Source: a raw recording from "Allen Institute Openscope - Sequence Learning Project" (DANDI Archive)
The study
Head-fixed mice on a running wheel passively watch three 2 s greyscale natural movie clips (A, B, C) while four visual cortical areas are imaged by multi-plane two-photon microscopy, before, during and after training on the fixed sequence A-B-C. It asks whether cortical neurons come to predict a learned sequence, and whether this is common to several areas.

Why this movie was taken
It is one recording of many, not chosen for its content, from a training session with no earlier one on record (repeats 166-176 of 500, 17 min in). Awake female mouse 688426, 145 days old, Cux2-CreERT2;Camk2a-tTA;Ai93(TITL-GCaMP6f); posteromedial visual cortex (PM), 161 µm deep. GCaMP6f in upper-layer excitatory neurons brightens when a cell fires. Left: fluorescence. Right: dF/F against each pixel's median in this clip, 0% (black) to +34% (white); decreases are not shown, and flickering speckle is noise. 142 frames over 59.32 s, about 0.42 s apart, each averaging 4 raw frames; smoothed, motion-corrected by the authors, 1.21 µm per pixel. Clips run back to back: A began at -1.2 s, B at 0.8, C at 2.8, A at 4.8, and so on every 2 s. Mean running speed is 0 cm/s in every 3 s bin except 54-57 s (5 cm/s).

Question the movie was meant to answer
Which cells, if any, change in brightness, when, and does this bear any relation to the clips or to running?

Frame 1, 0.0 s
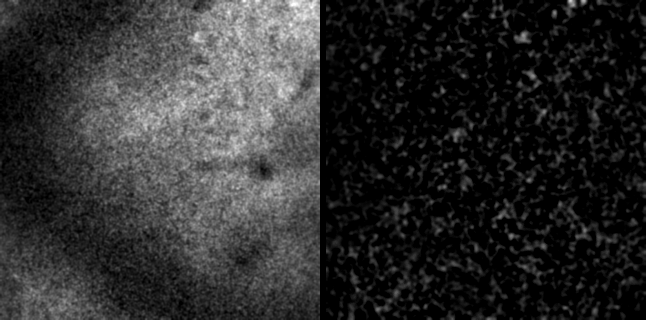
Upper-layer excitatory neurons of area PM lie here in a dense felt of dendrites and axons, all able to carry GCaMP6f. When one of these cells fires, calcium enters through voltage-gated channels and binds the sensor, which brightens within tens to hundreds of milliseconds and fades over roughly half a second to a second. A short burst should therefore last one to a few of these averaged frames, while single spikes may be lost. PM receives input from primary visual cortex and other visual and associative areas, and in other work its cells respond to visual motion and pattern and are modulated by arousal and running. The experiment asks whether repeating A-B-C lets such neurons anticipate the next clip.

Now the mouse sits still, 1.2 s into clip A, and the population is largely quiet. Diffuse baseline fluorescence comes mostly from neuropil, with few distinct cell bodies; the broad dim bands are probably shadows of surface vessels, and the small dark spots vessels in cross-section or unlabelled or nucleus-filled somata. Dim patches, one at the upper edge and one near the centre of the close-up, barely exceed the noise. They could be weak or fading calcium signals, but one frame cannot link them to clip A.

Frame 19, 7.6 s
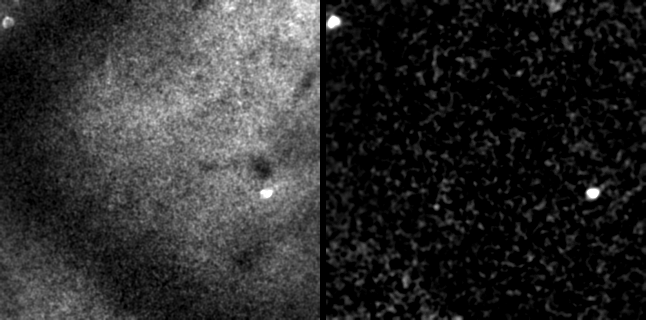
Single PM neurons fire in brief, isolated bursts while their neighbours stay quiet, the sparse activity typical of upper-layer excitatory cells. A lower-field soma lights strongly at 0.4 s, late in clip A, with a weaker cell in the upper field. The cell just below the dark vessel-like spot brightens moderately 0.9 s into B (1.7 s), and three small spots near the upper edge follow late in B (2.5 s). A soma just above the middle is already bright 0.6 s into C (3.4 s), is as bright at 1.0 s, and is back at baseline by 5.0 s, fitting a short burst followed by calcium clearance.

The next A is quiet. Then, 0.8 s into B, two cells far apart are bright that were not at 6.3 s: the one below the vessel-like spot again, and another in the upper left corner. The corner cell shows a ring, as expected when GCaMP6f fills cytoplasm but not nucleus.

The cell by the vessel has now fired at the same moment of B twice, the corner cell only once, so a stimulus-locked response is plausible for the first but unproven. The mouse is still, so running cannot explain these bursts.

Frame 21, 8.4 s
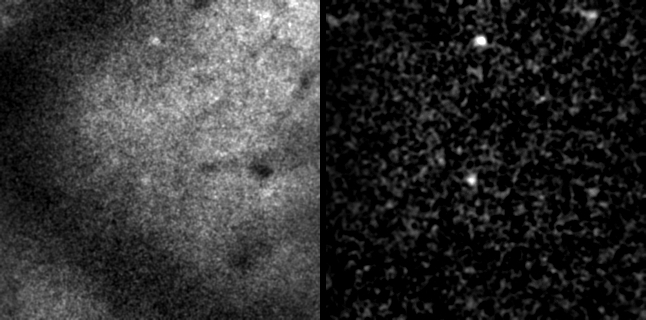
Activity passes from one sparse set of PM neurons to another while clip B is still playing. The cell beside the vessel-like spot and the corner cell dim together: both are weaker after 0.4 s, and by 0.8 s both are close to the noise. That decay suits calcium being pumped out of the cytoplasm and leaving GCaMP6f after a short burst, with little further firing.

At 8.4 s, 1.6 s into B, two other neurons light up, a stronger one near the upper edge and a weaker one left of centre. Neither stood out 0.4 s earlier, so both probably fired within the last few hundred milliseconds. A dim patch above the weaker one came up at 8.0 s and has mostly faded.

The upper-edge site is one of those that brightened 1.7 s into the previous B, and a second of them, toward the upper right, is dimly active again too. Different cells may therefore prefer different moments of the clip, although two repeats cannot yet rule out spontaneous firing. The mouse remains still.

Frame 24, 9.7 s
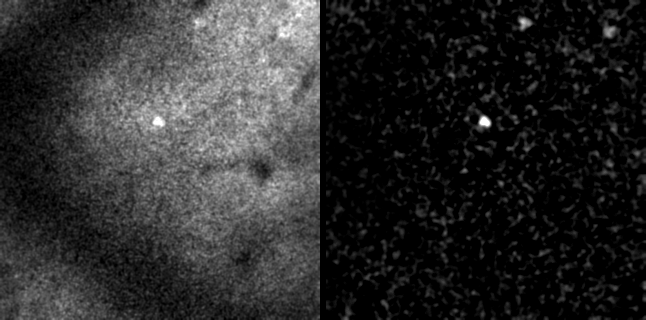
As clip B gives way to C, PM again hands activity from one sparse group of neurons to another, but now one cell sustains its response. The left-of-centre cell is gone by 8.8 s, and the upper-edge cell has weakened and then disappears by 9.3 s. Around the clip change, a cell right of centre and one near the upper right corner peak and fade within a frame. The latter was already dimly active in late B, so it did not simply respond to C's onset.

About 0.5 s into C, a compact soma just above the middle saturates the dF/F scale. Its raw fluorescence is still high or slightly higher at 9.7 s, suggesting repeated spikes that load calcium faster than it is cleared. Two weaker cells join near the upper edge.

The strong spot in the previous C, about 1 s in, was also near the middle. If it is the same neuron, this could be a clip-locked response, but two repeats cannot establish that, let alone prediction. The mouse remains still.

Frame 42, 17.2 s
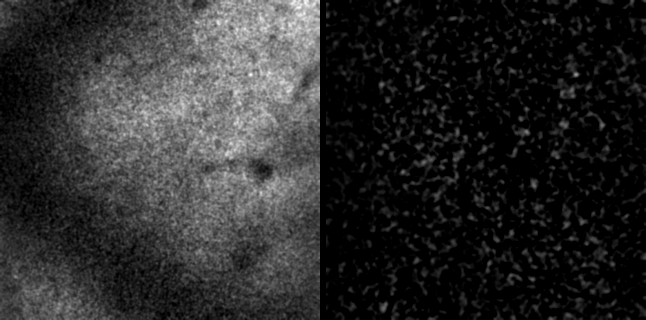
Three PM neurons repeat their activity at matching moments of the sequence, strengthening the case for clip-locked responses. At 13.5 s, 0.7 s into B, the cell beside the vessel-like spot and the ring-shaped corner cell brighten together, as they did 0.8 s into the previous B. Both are quiet late in A (12.2 s) and late in B (14.7 s).

The soma just above the middle, saturated 0.9 s into the last C, lights again at the same place. It is strongest 0.8 s into C (15.6 s) and already weaker at 1.2 s, so the later signal is a burst in decay; it is gone 0.4 s into A (17.2 s).

A stationary mouse and such specific pairings make running or general arousal unlikely drivers. These cells probably respond to particular images within B and C, while brief upper-edge signals at 12.2 and 16.0 s, from two different cells, have no clear counterpart yet. Nothing here shows firing before the preferred clip, so ordinary sensory drive suffices without prediction. Few repeats still leave room for coincidence.

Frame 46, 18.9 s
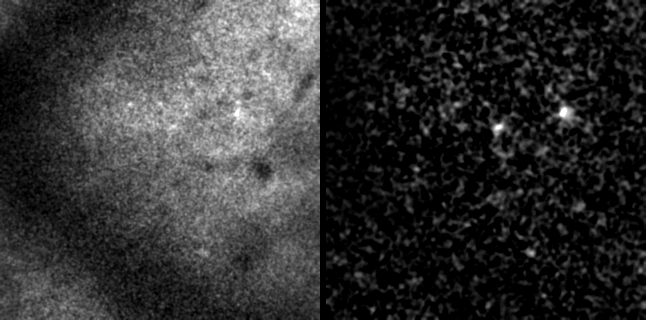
PM keeps its sparse firing through clip A, with most activity in its second half. After a quiet stretch up to 0.9 s into A, a neuron at the upper edge saturates dF/F at 1.3 s (18.1 s) and is much fainter by the next frame. The signal 1.4 s into the previous A came from the same place, so this is the counterpart missing until now and the first sign of a cell tied to mid-to-late A.

At 18.5 s, 1.7 s into A, a lower-field soma saturates, then falls to a weak remnant within 0.4 s. The soma that fired 1.6 s into A at 0.4 s lay at the same place, although it was silent in the A after that and barely raised in the last one, so any late-A response is unreliable. Such rapid fading is plausible for GCaMP6f after a short burst.

By 18.9 s, 0.1 s into B, two more cells above the middle light up. Retinal-to-cortical delay and the sensor's rise leave little time for a B response, so late-A drive or spontaneous firing is at least as likely; one event does not show prediction. The mouse remains still.

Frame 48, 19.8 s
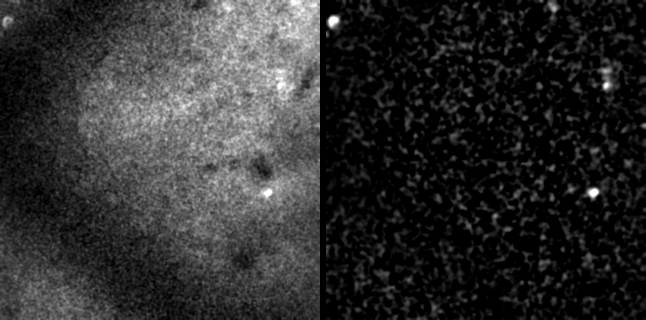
The same pair of PM neurons, the cell beside the vessel-like spot and the ring-shaped corner cell, fires together in B for the third repeat running. Both are dark 0.1 s into B (18.9 s), saturate dF/F by 0.6 s (19.4 s) and remain bright but slightly reduced at 1.0 s, as calcium clearance begins to outpace entry. Earlier they were bright 0.7-0.8 s into B, so chance is now an unlikely explanation.

Their onset after B begins leaves time for retinal and cortical delays, so early B images, or the A-to-B change itself, probably drive them. Because B always follows A here, sensory drive cannot be separated from a learned effect of order.

The two cells active at 18.9 s are gone by 19.4 s, consistent with brief bursts. At 19.8 s a weaker, possibly two-part signal appears beside the upper-right vessel, with a faint one at the upper edge; neither has a confirmed counterpart. The mouse remains still.

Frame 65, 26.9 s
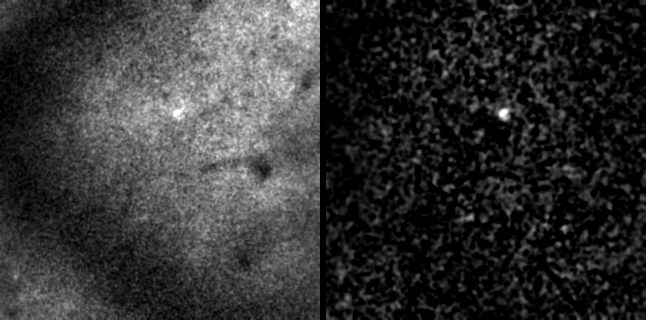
The C-linked soma above the middle fires strongly again 0.7-1.1 s into C (21.5-21.9 s), its fourth C in a row, and an upper-edge cell joins it at 21.9 s as it did, at the same place, in the first two. So this is by now as regular a response as that of the B-linked pair.

That pair responds for a fourth repeat, but its two members are not equally reliable. The cell beside the vessel-like spot is bright from 0.4 s into B and saturates dF/F at 0.9 s (25.7 s), while the ring-shaped corner cell shows only a weak signal. Fewer spikes or a slight focus shift could explain this. Both are dark late in A (24.4 s), so nothing shows firing ahead of B.

The upper-edge A-linked neuron brightens from 1.2 to 1.6 s into A, its third A in a row.

Now, 0.1 s into the next C, a different soma above the middle saturates, about 25 µm from the C-linked one. It was dark 0.2 s into the last C. Each frame pools about 0.4 s, so the first images of C may just contribute, but late-B drive or spontaneous firing is likelier than anticipation. The mouse remains still.

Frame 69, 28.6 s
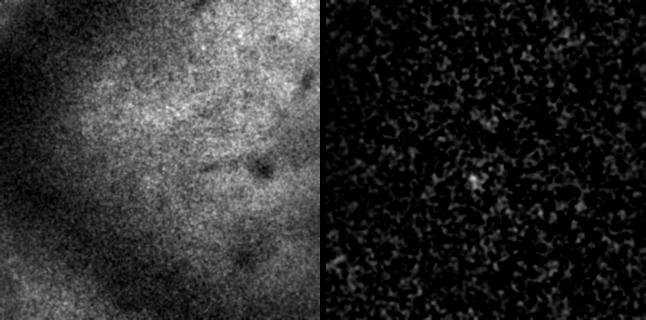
Two neighbouring PM neurons hand over activity as clip C begins. The soma bright 0.1 s into C has faded to a faint trace by 27.3 s, suggesting a short burst that began around the end of B. By then, 0.5 s into C, the C-linked soma about 25 µm away has lit up, for its fifth C in a row. The vessel-like spot barely moves, so these are two cells rather than one displaced.

The C-linked neuron peaks at 1.0 s into C, then dims at 1.4 s and is near noise at 1.8 s. Its signal grows over two frames, which suggests spiking continued for several hundred milliseconds before calcium clearance took over.

The first neuron could be answering late B or anticipating C. A recording of this field four days earlier, before any training and with clips in random order, favours the former: a soma at the same place lit at the end of seven of eight Bs, whether A, B, C or a grey screen followed, and was silent when C came after another stimulus.

A dim patch below the middle at 28.6 s resembles one late in the C at 16.4 s, but both are near noise. The mouse remains still.

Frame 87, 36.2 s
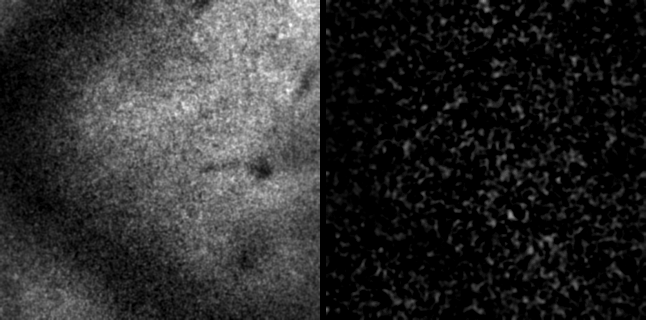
The C-linked soma near the middle skips its turn, its first failure in six Cs: nothing rises clearly there at any point from 32.8 to 34.8 s. Driven cells can fail when input falls just short of spike threshold, or a spike or two may go undetected. Its usual upper-edge partner still brightens 1.3 s into this C (34.1 s), so clip-driven input reached PM and the two cells can fail separately.

B's responses are weak as well. The cell beside the vessel-like spot rises only modestly 1.2 s into B (32.0 s), and the ring-shaped corner cell is barely raised. At 1.6 s (32.4 s) two cells far apart on the right brighten, the upper one at a site already active late in earlier Bs, with a faint haze beside rather than on the corner cell; all are dark by 33.7 s. The soma that led the last handover is weakly up at the B-to-C change (32.8 s).

The A-linked upper-edge neuron fires strongly 1.1-1.5 s into the first A (30.3 s) but is only faintly raised in the second (36.2 s). The patch below the middle recurs at 34.5-34.9 s, a hint of a late-C response at most. The mouse remains still.

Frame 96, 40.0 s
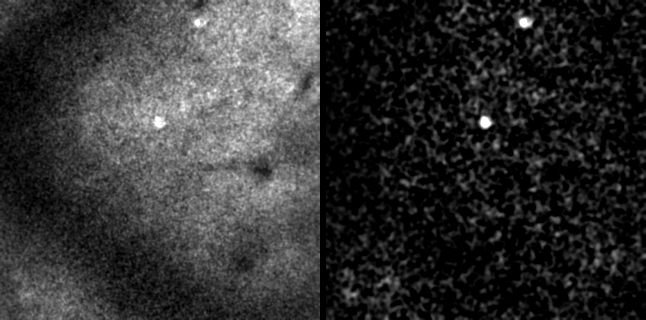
The B-linked pair in PM fires together again. Both cells are dark 0.2 s into B (37.0 s) and bright by 0.6 s, so they respond to B's opening images or to the A-to-B change, with no sign of firing ahead of it. At 1.1 s the corner cell still saturates dF/F while the cell beside the vessel-like spot is fading, and both are near noise by 1.9 s. The corner cell, weak in the last two Bs, is now the stronger, so response strength varies separately in each neuron, probably with its own synaptic input and excitability. Just before, 1.8 s into A (36.6 s), the lower-field soma seen late in A at 0.4 and 18.5 s fires once more.

The C-linked soma near the middle is barely above noise 0.7 s into C, then saturates at 1.2 s, a sharp burst onset. Its response has returned after the skip, but later than the 0.5-0.8 s of earlier Cs. Its upper-edge partner fires with it, at the place where it lit in several earlier Cs, including the one the soma skipped. The mouse remains still.

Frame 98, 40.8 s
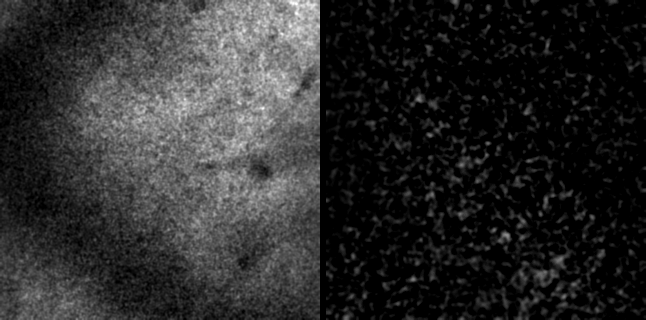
The two PM neurons that fired together in mid-C fall silent, and no other cell takes over as C ends. Both the soma near the middle and the upper-edge cell saturated dF/F 1.2 s into C. By 1.6 s only faint traces remain, and by 40.8 s, at the switch to A, both are lost in the noise. Firing probably stopped soon after 40.0 s, letting pumps and exchangers clear the calcium.

The middle soma fades faster than in the C at 28 s: there its rise fell from about 40% to 20% in one frame, here from 38% to 11%. A shorter burst would explain this. The tissue texture stays in register and as sharp as usual, so a focus shift need not be invoked.

A faint patch below the middle barely exceeds the noise, so it adds little to the hint of a late-C response. No neuron clearly fires ahead of A here, and the mouse remains still.

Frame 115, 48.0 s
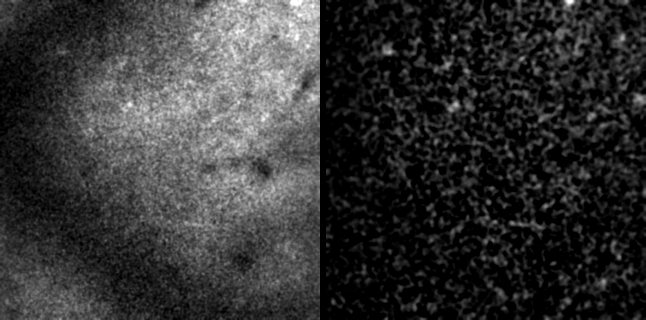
The PM neurons repeat much of their A-B-C pattern, and the B-linked pair fires together once more, with staggered onsets. The corner cell brightens moderately 0.5 s into B (43.3 s), while its partner below the vessel-like spot is barely above noise; by 1.0 s (43.8 s) both are bright, so the partner was late rather than failing. By 44.6 s, late in B, a signal about 30 µm further in has replaced the corner one although the vessel has not moved. This is a neighbouring cell, at a site also active late in B at 2.5 and 38.7 s.

The C-linked soma above the middle saturates dF/F 0.6-1.1 s into C and its upper-edge partner joins at 1.1 s (45.9 s); the soma is dark by 1.9 s. The A-linked upper-edge site brightens 1.3 s into A (42.1 s) and again at 1.2 s (48.0 s).

At 48.0 s fluorescence rises by 2-5% across the upper field, for one frame, and a thin neurite appears. The tissue texture matches other frames as well as ever, so a focus shift is not evident. A brief rise in neuropil calcium is possible, but one frame cannot establish it. The mouse is still.

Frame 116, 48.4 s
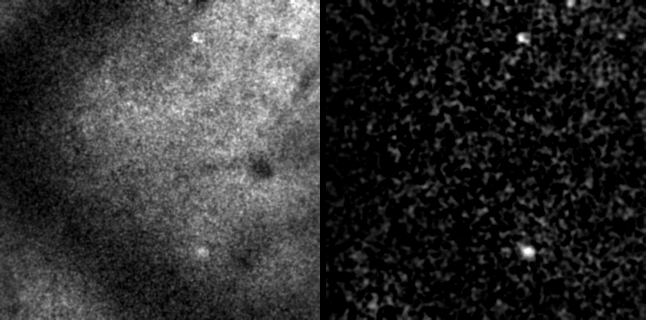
PM hands its late-A activity to two other neurons as the upper-edge cell falls quiet. That cell was bright 1.2 s into A and is weaker at 1.6 s, as expected when calcium clears after a short burst.

Two widely separated somata, one in the upper field and one in the lower field, are now bright where neither stood out 0.4 s earlier, so both probably fired within this interval. The lower one lies where a soma fired 1.6-1.8 s into A at 0.4, 18.5 and 36.6 s, and the upper one was also active at 0.4 s, making the pair late-A cells rather than chance firers. In other As, such as at 24.4 s, the lower cell barely rose or stayed silent, so its response is unreliable. Firing 0.4 s before B could be called anticipation, but in the same field four days earlier, with clips in random order, a soma at the lower cell's place fired late in A before A, B, C or grey, so late-A images suffice.

The diffuse rise shrinks and the thin neurite vanishes, so whatever raised fluorescence lasted about one frame. The mouse remains still.

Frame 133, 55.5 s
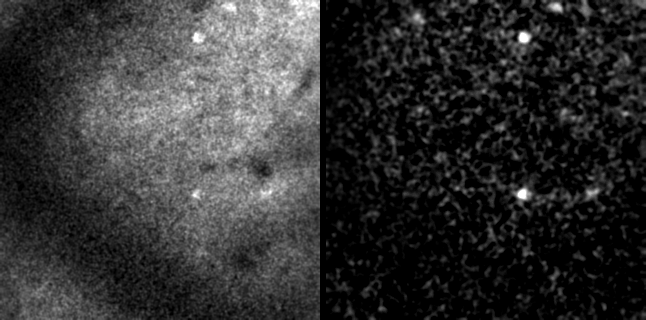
PM replays its sequence-linked activity, and then more cells than usual become active as the mouse runs. Both B-linked cells saturate dF/F 0.8 s into B (49.6 s). The soma seen at 26.9 s lights again 0.1 s into C (50.9 s), and by 0.9 s its C-linked neighbour and the upper-edge partner are bright. This repeats the handover at 26.9-27.3 s, so the first neuron is probably driven by late-B images.

The upper and lower late-A somata return together 1.5 s into A (54.3 s) and are stronger still at 54.7 s, with the A-linked upper-edge cell beside them.

Running averages 5 cm/s over 54-57 s. From 54.3 s three to five somata are bright in each frame, against fewer than one on average before. The upper soma stays saturated past the end of A, and a cell left of the vessel-side B neuron, silent until now, fires from 55.1 s. At 55.5 s, 0.7 s into B, the corner cell is dark and its partner weak, and the upper field rises diffusely. Arousal-related modulation could recruit these cells, but one bout, with slight changes in tissue texture, cannot prove it.

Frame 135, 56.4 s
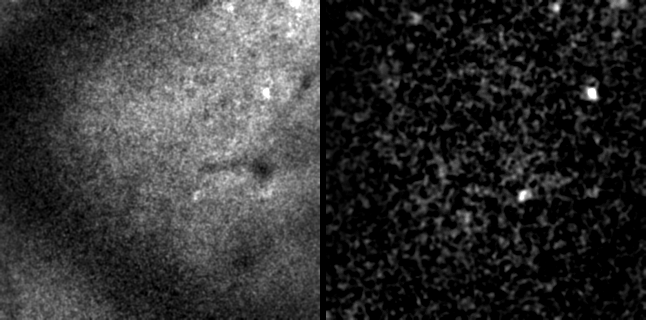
The B-linked cell beside the vessel-like spot responds during the running bout after all, only late. It was weak 0.7 s into B, saturates dF/F at 1.2 s (56.0 s), then nearly vanishes by 1.6 s, so the previous frame had probably caught its response building rather than failing. In several Bs it was bright by 0.4-0.7 s, but at rest it was also late at 32.0 and 43.8 s, so this delay needs no effect of running. Its corner partner shows at most a faint signal.

The upper soma drops to near noise within 0.4 s, ending its late-A burst, whereas the cell left of the B-linked neuron stays bright across all three frames, probably with continued spiking; it has fired in no earlier B. An upper-edge cell peaks at 56.0 s and fades. At 56.4 s a right-side neuron saturates, without a counterpart: neither cell seen 1.6 s into B at 32.4 s lay there.

Four or five somata are bright in each frame, several times the number in the same stretch of any earlier repeat. That is still a small fraction of the field, but it suggests that more PM neurons are active during running.

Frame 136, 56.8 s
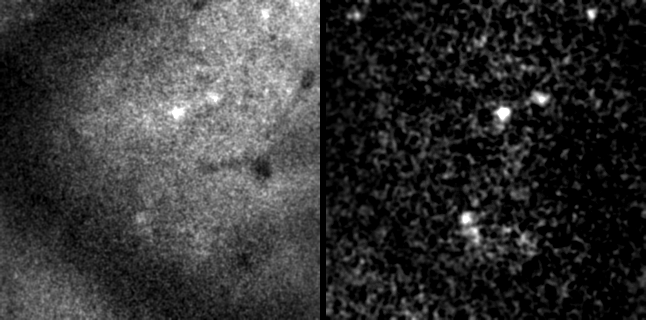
A set of PM neurons that fires around the B-to-C change lights up together. A soma above the middle saturates, with another up and to its right and two near the upper right and upper left edges; none stood out at 56.4 s. The first is the soma seen at this change at 26.9 and 50.9 s, and the other three were active together at the one at 8.8 s. A frame pools about 0.4 s, so C's first images cannot be strictly excluded, but the end of B is the likelier drive. In the random-order recording four days earlier, somata at the first site and near the upper left edge lit around the end of B whatever came next, even a grey screen, so anticipation of C is not needed.

The right-side cell and the one left of the B-linked neuron both drop from bright to near noise, so the latter's sustained firing has probably ended, although slight changes in tissue texture suggest focus could speed the loss.

A two-part signal below the middle grows from a faint patch, either two adjacent cells or a soma and its process. The mouse is still in its running bout, and about six somata are bright at once, among the most in the movie: activity is broader than at rest, though far from a population surge.

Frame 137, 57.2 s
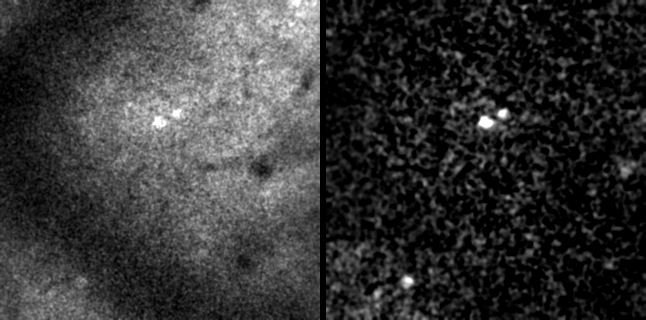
The two neighbouring PM neurons above the middle repeat their handover across the B-to-C change, the third clear pairing after those at 26.9-27.3 and 50.9-51.7 s. The soma that saturated dF/F at the switch stays in place but shrinks to a smaller spot, as expected when firing slows and calcium is cleared. About two cell widths (25 µm) away, its C-linked neighbour now saturates, 0.4 s into C. It was dark at the switch, so early C images can plausibly drive it, whereas the first cell more likely answers late B. Two sensory responses in succession explain the order; nothing in it calls for anticipation.

The weaker cell up and to the right, the two-part signal below the middle and the upper-right cell are all lost in the noise, consistent with short bursts. A lower-left soma brightens, without a confirmed counterpart. The running bin has just ended, and the C-linked response evidently occurs with or without recent running.

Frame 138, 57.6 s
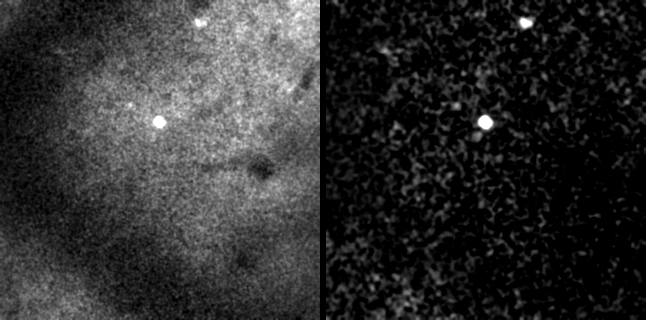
The C-linked PM neuron keeps firing, while its neighbour, which led the handover, falls silent. The C-linked soma already saturated dF/F 0.4 s into C. At 0.8 s its raw fluorescence is brighter and fills a rounder area, so calcium has probably built up through continued spiking rather than decaying from a single early burst. The neighbour is lost in the noise, completing the fade that began after the B-to-C switch.

Its upper-edge partner, dark 0.4 s ago, now saturates as well. The same site lit in most earlier Cs, among them those at 3.8, 9.7, 21.9, 40.0, 45.9 and 51.7 s, usually a frame or so after the soma. The two thus form a second co-active pair, driven by C's images much as the other pair is by B's, although the partner can also fire when the soma stays silent (34.1 s). Both responses follow C's onset, so sensory drive suffices.

The lower-left soma vanishes after a brief burst. The mouse is still again, so this firing does not depend on ongoing running.

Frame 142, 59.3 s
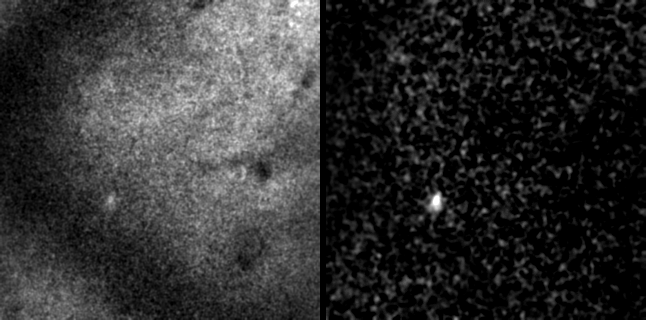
PM's C-linked activity widens to include an immediate neighbour, then collapses before A begins. The C-linked soma and its upper-edge partner still saturate dF/F 1.3 s into C. A soma right beside the first, only faintly raised 0.4 s earlier, now saturates too, and a cell up and to the right joins. The neighbour was silent in every earlier C, and the tissue texture changes most at this moment, so a small focus shift may have helped reveal it. By 1.7 s most have weakened, and 0.1 s into A they are near or in the noise, as expected when spiking stops and calcium is cleared. The adjacent cells thus start at different times yet decay together.

A faint patch below and left of the middle, present 0.1 s into A, becomes a bright soma by 0.5 s. It starts about when A does, so late-C drive or spontaneous firing is likelier, with A perhaps adding to it; no counterpart is confirmed.

The mouse is still, and fewer somata are now bright than during the bout. Overall, a few neurons respond at fixed clip times, some in nearly every repeat, and more cells were active during and just after the one running bout.

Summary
Upper-layer excitatory neurons of PM receive clip-driven input through visual pathways. When one spikes, calcium enters and GCaMP6f brightens; when spiking stops, the signal fades. At rest fewer than one soma per frame was bright on average, usually for one to three frames, against quiet neighbours.

Much of this recurred with the sequence. The cell beside the vessel-like spot rose in all ten Bs, usually 0.6-1 s in, weakly at 32.0 s. A corner cell about 380 µm away joined it clearly in six (7.6, 13.5, 19.4, 37.4, 43.8, 49.6 s). A soma above the middle fired in nine of ten Cs, missing only the one at 32.8-34.8 s, often with an upper-edge partner. Other cells fired late in A (an upper-edge cell in most repeats; lower and upper somata at 0.4, 48.4, 54.3 s) or around the B-to-C change (8.8, 26.9, 50.9, 56.8 s). Some bursts had no counterpart.

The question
The movie answers most of it. Individual neurons clearly brighten, and several do so at repeatable clip times: the B pair is dark at 18.9 s and bright at 19.4 s, among other repeats. Shifting each repeat at random in time almost never gave locking as strong as that of the B, C or late-A cells, while cells with single bursts failed this test.

Running is not required, since nearly all of this happened at rest. During the one bout (54-57 s), however, about four somata were bright per frame, against 0.6-2 in the same part of earlier repeats, and 2.7 just after. The same mouse showed a similar rise while running the next day (about 3 against 1). This fits recruitment by running or arousal, although slight tissue motion accompanies it; in other work PM activity more often fell with running speed [PMC8967903].

Prediction is not needed. Four days earlier, before training and with clips in random order, somata at the same places fired at the same moments of A, B and C. A learned change in strength remains untested.

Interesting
1. The B-linked cells fire together although far apart, yet their strengths vary separately (25.7, 37.9, 56.0 s). They may share visual drive while differing in local input or excitability. I am sure of the co-activity, less sure of the cause. Trial-by-trial correlations across all 500 repeats, with motion controls, would test this.

2. Two neighbours 25 µm apart hand over activity across the B-to-C change (26.9-27.3, 50.9-51.7, 56.8-57.2 s). In random order, the first one's place lit at the end of seven of eight Bs, whatever followed, so it answers late B or its offset rather than anticipating C. I am fairly sure of this, given that cells were matched by position. Whether training adds anything would need the same cells tested in random order afterwards.

3. The C-linked soma varies from silence (33-34.8 s) to sustained firing (57.2-58.5 s), while its partner still fired at 34.1 s. Input may hover near spike threshold, or gain may drift with arousal or eye position. The variation is visible, its cause a guess. Pupil and eye tracking would help.

